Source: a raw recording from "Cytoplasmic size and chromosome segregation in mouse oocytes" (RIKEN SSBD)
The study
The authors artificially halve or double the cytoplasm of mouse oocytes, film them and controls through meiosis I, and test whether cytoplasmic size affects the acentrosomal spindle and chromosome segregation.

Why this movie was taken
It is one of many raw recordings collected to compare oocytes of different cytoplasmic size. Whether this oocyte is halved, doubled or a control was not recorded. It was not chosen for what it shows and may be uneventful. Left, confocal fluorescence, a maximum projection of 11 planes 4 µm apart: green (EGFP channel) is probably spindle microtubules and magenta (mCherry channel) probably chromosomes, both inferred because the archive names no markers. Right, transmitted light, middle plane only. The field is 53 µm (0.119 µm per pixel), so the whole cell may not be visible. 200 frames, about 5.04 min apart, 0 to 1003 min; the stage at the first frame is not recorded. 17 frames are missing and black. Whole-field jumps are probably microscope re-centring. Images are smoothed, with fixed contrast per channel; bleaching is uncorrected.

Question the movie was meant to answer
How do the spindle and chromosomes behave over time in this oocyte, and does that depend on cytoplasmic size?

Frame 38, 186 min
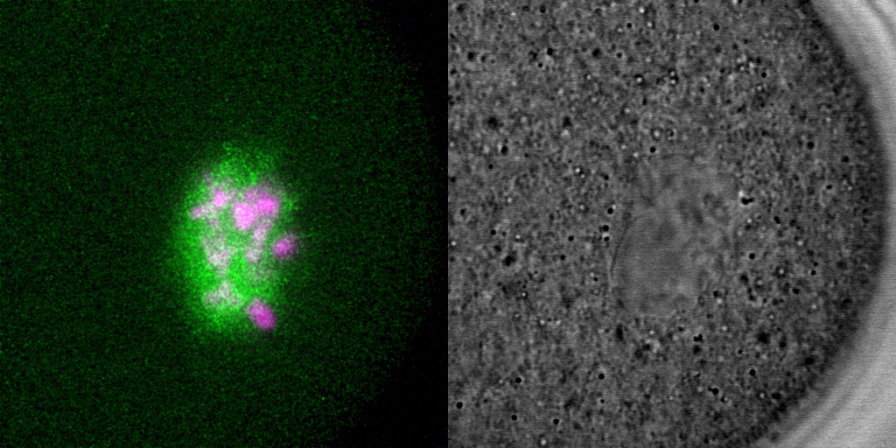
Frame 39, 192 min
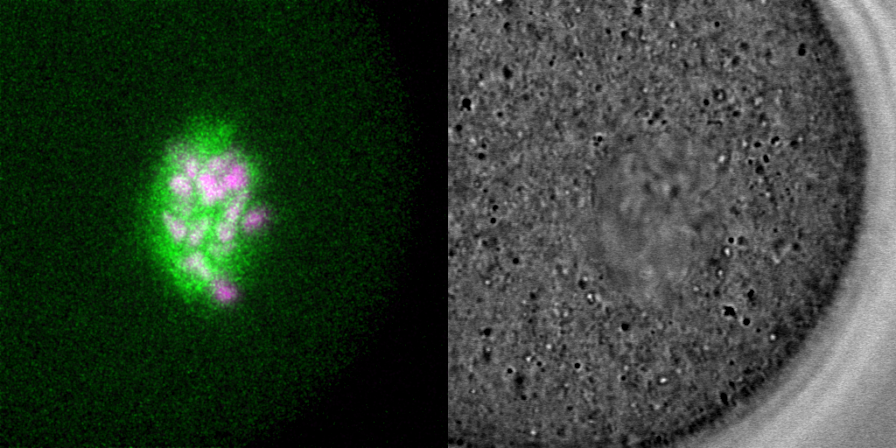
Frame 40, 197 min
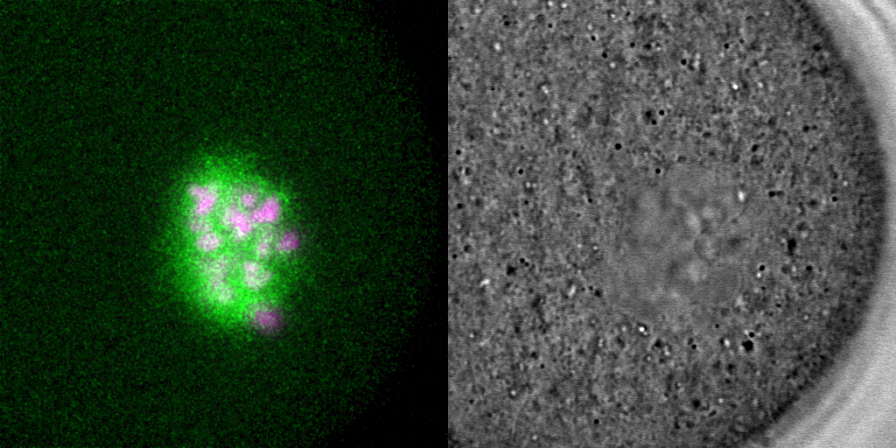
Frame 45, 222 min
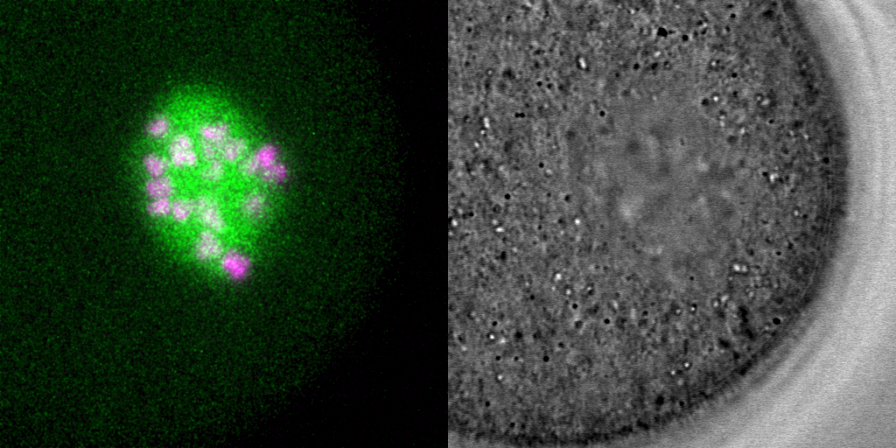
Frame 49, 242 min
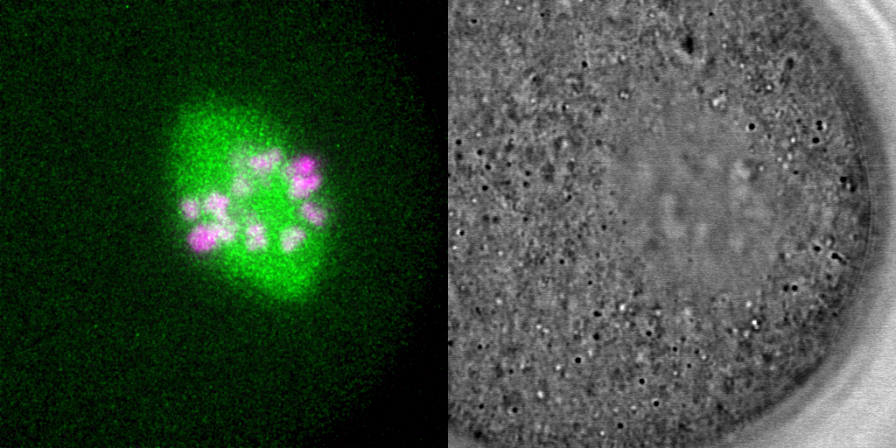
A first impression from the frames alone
The spindle turns almost a full circle in one direction while the nearest cortex stays on the same side. The notes describe many separate turns. In order, they nearly all go the same way. By eye, the axis is roughly parallel to the cortex at 186 min, tilts at 242-257 min, is pole-on to the cortex at 343 min, oblique at 383 min, parallel again at 544-585 min, pole-on again at 771-811 min and oblique at 1003 min. This adds up to roughly 300 degrees in one sense, with only small reversals at about 383-423 and 630-655 min. If the whole oocyte rolled in the image plane, the off-centre spindle would be carried around with its near cortex, yet that cortex stays on the same side throughout. In-plane rolling, which the notes offered, is therefore unlikely, and the spindle probably rotates relative to the cell. Random rocking need not accumulate in one sense. A steady torque could come from cytoplasmic flow shearing one flank of an eccentric spindle, from actin or from microtubule chirality. Steady rotation could also keep a pole from settling at the cortex. Handedness cannot be claimed from one cell of unknown image orientation.

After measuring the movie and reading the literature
Egg-cell spindle slowly turns nearly full circle
In two of four filmed mouse egg cells, the chromosome-carrying spindle turned about a full circle, mostly in one direction, while the nearest cell edge stayed on the same side; what turns it is unknown.

Three things could not be tested: whether cytoplasm and cortical material turn with the spindle, the 3D axis, and the cause. What follows is about the projected spindle axis relative to the cell outline.

The mouse meiosis I spindle is usually described as forming near the cell centre and moving straight to the nearest cortex, pole first. Here, once formed, it lies off-centre beside one stretch of cell edge and turns, slowly and mostly in one sense, for about 14 hours without reaching anaphase.

The turn is real. The spindle's long axis accumulated +326 degrees counter-clockwise as displayed, with no step above 17 degrees and never seen end-on. The chromosome plate agrees within a median of 9 degrees, and steps between 60-min bins are positive 13 times out of 13. Edge chromosomes can be followed around parts of the turn. The largest reversal is 29 degrees, at 418 min. The speed is not steady: about 75 degrees per hour near 276-376 min and 9-27 otherwise; changing tilt, lost in the maximum projection, could exaggerate such bursts but hardly the net turn.

The cell does not roll rigidly in the image plane. The nearest edge keeps its direction (SD 10 degrees, net 13) with the spindle 10-16 um from the fitted cell centre; by inference, rolling would carry the spindle around. Granules are no more alike after 5 min than in unrelated frames, so movement of the cytoplasm stays open.

Is it driven? A zero-mean random walk with the same steps never produced the net turn in 20,000 draws. The sibling L18 turned +432 degrees, also counter-clockwise, but only from about 310 min until anaphase, and its correlated bins make its p values too small. Against: L32 made one shorter turn compatible with chance, L31 wandered, 5-min steps are uncorrelated, and the test was chosen after seeing the data. So sustained turning occurs in 2 of 4 oocytes, and I put a persistent bias at about even odds. 'Steady' is not right, and flow, actin or microtubule torque is not shown. Two cells cannot establish handedness, and size class is unrecorded.

The source abstract does not mention spindle turning; its full text was not available. The nearest paper, PMC8077531, says the mouse meiosis I spindle does not rotate or oscillate in metaphase; these possibly manipulated oocytes disagree. PMC6959240 models torque from asymmetric actin, a plausible but untested mechanism; PMC8448345 treats triggered rotation in meiosis II. I found no report of near-full-circle turning in meiosis I in open-access text. Next: 3D axes from the original stacks by size class, faster transmitted-light imaging, and FMN2 or Arp2/3 perturbation.

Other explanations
1. Random rotational wandering of a weakly anchored spindle. For: L31 and L32 fit it; rate in main is bursty; 5-min steps are uncorrelated. Against: demeaned random walk rejected in main (0 of 20,000) and nominally in L18 (p about 0.001 or less, overstated). About 0.4 as the full account.
2. Rigid whole-cell rolling in the image plane. Against: edge direction SD 10 deg while the axis turns 326 deg. About 0.05.
3. Spindle and inner cytoplasm turning together inside a still outline, or cortical material sliding along it. Untested: granules do not correlate over 5 min (0.248 versus 0.247 in unrelated frames; spindle region 0.363 versus 0.306). It changes the cause, not the turn; about 0.3.
4. Projection or axis-swap artefact. The maximum projection loses tilt and can distort the rate, including the bursts. Against it making the net turn: steps at most 17 deg, aspect ratio at least 1.24, plate agrees, edge chromosomes followed. Under 0.05 for main; higher, about 0.1, for L18 (aspect ratio down to 1.09, a 45-deg step), though its chromosomes can be followed in frames 66-79.
5. State caused by micromanipulation, injection or arrest. Main shows no anaphase by 1003 min; L18 turns and then reaches anaphase, which argues against arrest as the sole cause. Group unknown; open.

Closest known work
Nearest: PMC8077531 (opened, passages). It states that the mouse meiosis I spindle does NOT undergo oscillation or rotation during metaphase and migrates straight along its long axis, unlike Xenopus oocytes where spindles rotate. Same cell type and stage; opposite statement. Left as new: 2 of 4 oocytes with a near-full or full projected turn; but these oocytes may be manipulated, so this is not a clean contradiction.
PMC6959240 (opened, passages): mouse meiosis I migration by FMN2 actin; its model gives the spindle a rotational degree of freedom set by actin forces. The passages report no sustained turn.
PMC8448345 (opened, passages): meiosis II spindle rotation from parallel to perpendicular after activation, direction biased by initial asymmetry. Different stage, size and trigger.
PMC9235856 (not opened; abstract): chirality and twist within mitotic spindles, not end-over-end turning.
PMC3128265 (opened, passage): 3D spindle tracking in mouse meiosis I; positioning and speed only in the passage seen.
PMC6063951 (opened, passage): single bivalents rotate, not the spindle. PMC7253481 and PMC4725770 (opened): searched words on rotation not found.

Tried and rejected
Granule tracking in transmitted light by block correlation: no better than unrelated frames in the cytoplasm, so cytoplasmic rotation or shear is untestable at 5-min sampling. Plate normal alone: unreliable before a plate forms. Exponent of mean-square angular displacement (1.51 main, 1.78 L18, 1.35 L32, 0.73 L31): unreliable from single traces. Common handedness: not testable with two clear cases. Link to cytoplasmic size: not testable, size class not recorded. 3D axis: original stacks not available.

